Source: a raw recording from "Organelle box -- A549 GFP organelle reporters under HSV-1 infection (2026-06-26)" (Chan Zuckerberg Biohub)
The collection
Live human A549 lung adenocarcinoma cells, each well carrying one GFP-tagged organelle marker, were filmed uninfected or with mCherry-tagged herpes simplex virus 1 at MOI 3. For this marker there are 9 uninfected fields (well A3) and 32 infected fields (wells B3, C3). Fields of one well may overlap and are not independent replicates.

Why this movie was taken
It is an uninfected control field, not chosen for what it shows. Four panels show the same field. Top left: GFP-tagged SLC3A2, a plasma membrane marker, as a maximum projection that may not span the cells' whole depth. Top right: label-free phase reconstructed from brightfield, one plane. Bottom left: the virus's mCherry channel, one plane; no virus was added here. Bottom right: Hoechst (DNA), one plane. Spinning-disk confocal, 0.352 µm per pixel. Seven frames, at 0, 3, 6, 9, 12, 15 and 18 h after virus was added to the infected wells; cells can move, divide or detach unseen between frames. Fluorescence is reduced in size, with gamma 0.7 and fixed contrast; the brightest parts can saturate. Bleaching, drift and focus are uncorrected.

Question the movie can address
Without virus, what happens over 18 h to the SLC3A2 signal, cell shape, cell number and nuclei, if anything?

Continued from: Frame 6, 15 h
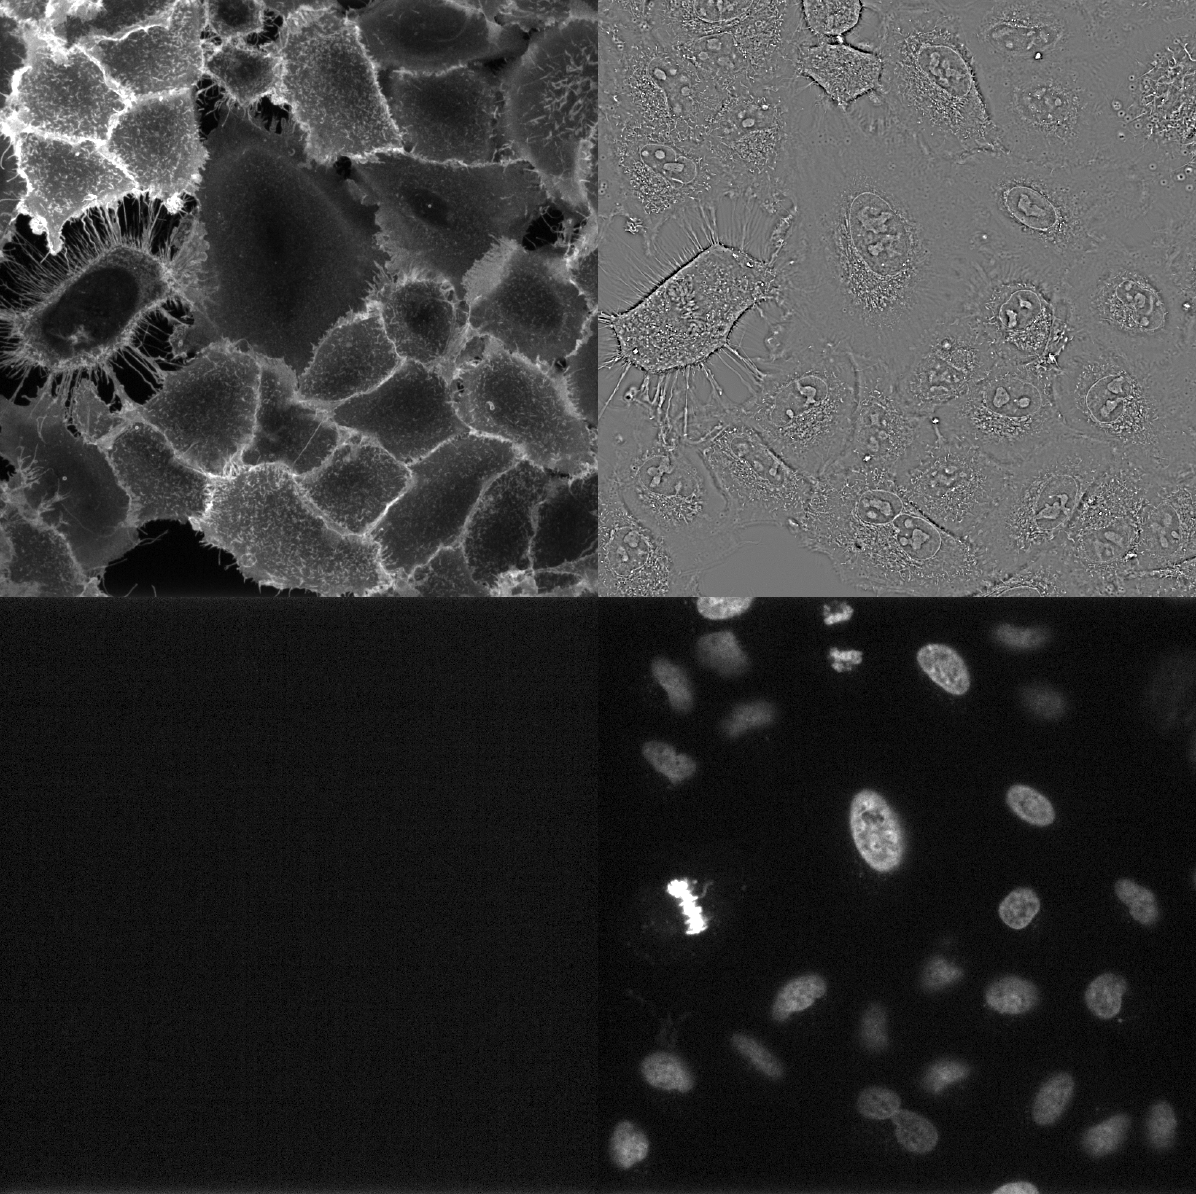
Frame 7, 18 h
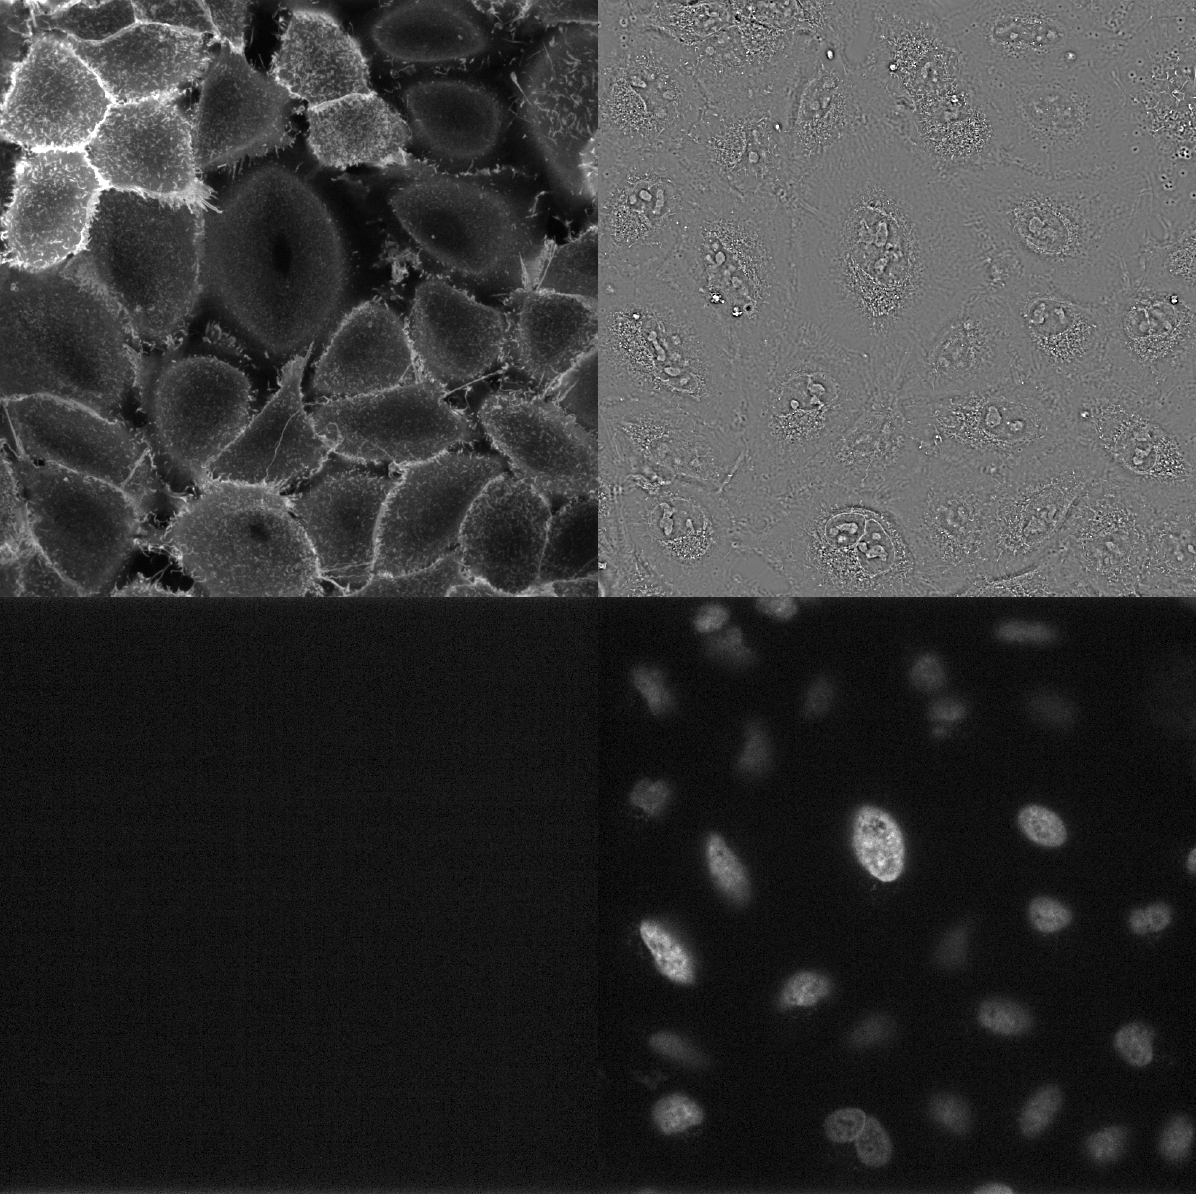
Mitosis has gone to completion: the cell at metaphase at 15 h has apparently become two respread daughters, one below the SLC3A2-bright patch and one at the left edge. They lie at opposite ends of the mother's long axis, as its crosswise plate predicted. Their retraction fibres are gone, and their smooth nuclei show nucleoli in phase, so they have probably entered G1. Both nuclei are large and Hoechst-bright, perhaps because the mother had high DNA content.

The long cell near the top has apparently also divided, giving two small cells with compact nuclei and an SLC3A2-rich border. Visible nuclei reach about 33, from 19 at 0 h, including exchange at the edges, and the lower gap has nearly closed.

The broad lower cell still holds two touching nuclei inside one outline, strengthening the binucleate reading. Shrunken SLC3A2 outlines elsewhere, including the large central cell, probably reflect a higher sampled depth, as at 3 h. Without virus, SLC3A2 stays at surfaces and contacts, and mCherry stays empty.

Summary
These uninfected A549 cells remained a living, cycling epithelial population. SLC3A2 is known to bring amino-acid transporters to the surface and to bind integrins, supporting growth and adhesion. Here it marked microvillus-like projections, ruffles, retraction fibres and cell contacts throughout.

At 0 h, about 19 nuclei lay in a loose sheet. Probable early-G1 daughters appeared by 3 h and had respread by 6 h. By 9 h several more cells had apparently divided, and the SLC3A2-bright pair had become a four-cell patch. By 12 h two likely sister nuclei, in separate outlines at 9 h, shared one broad cell. At 15 h, one large cell was at or near metaphase, suspended among retraction fibres, while a top-edge pair remained joined by a narrow bridge. By 18 h, the metaphase cell had apparently become two respread daughters, and about 33 nuclei were visible.

Division and migration, including entry at the edges, nearly closed the lower gap. Rounding and respreading thus temporarily reshaped cells, while SLC3A2 remained at the surface of mothers and daughters.

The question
Without virus, visible nuclei rose from about 19 to 33, and cells became smaller and more closely packed. Nuclei passed through condensation and recovery, with no widespread shrinkage or fragmentation. SLC3A2 kept its surface and contact pattern, and mCherry stayed essentially empty. Outside the bright patch, mean SLC3A2 signal over the area it visibly covered stayed within about 20% of its 0 h value, without a trend. That visible coverage grew here and in three other uninfected fields of the same well.

The movie answers clearly for growth and localization: compare 0, 9 and 18 h for crowding, and 15 with 18 h for mitosis and recovery. It answers only partly for SLC3A2 amount, because sampled depth and bleaching confound brightness and the brightest cells partly saturate. Most outline changes at 0, 6 and 18 h probably reflect depth. Three-hour gaps hide lineages and deaths, and these fields share one well.

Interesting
1. The SLC3A2-bright pair became four similarly bright cells, and the patch stayed about 2.3 to 3 times brighter than the rest. This could mean heritable expression or tag copy number. I am fairly confident of the persistence, less so of the cause, and one of the two cells may already have been binucleate. Sorting bright and dim cells, then following clones and measuring endogenous SLC3A2, would test it.

2. The lower cell held two touching nuclei without an SLC3A2 border from 12 to 18 h. They are probably the sisters born around 6 h, judging by position, size and Hoechst. Late abscission failure can leave a binucleate cell (PMC5192180); fusion or overlapping cells remain possible. Frames every few minutes, full z-stacks and mixing two differently labelled populations would separate these.

3. The cell at metaphase at 15 h stayed elongated amid many retraction fibres, and its apparent daughters lay near its long axis. At 12 h its nucleus held about twice the single-plane Hoechst of another cell shortly before division, which suggests extra DNA. Incomplete rounding, high DNA content and adhesion-guided or shape-guided spindle orientation may be linked. I am confident of the plate and fibres, moderately of the daughters, and unsure of the link. Integrated Hoechst through full stacks, a spindle marker, micropatterned adhesion and laser cutting of fibres could test it.

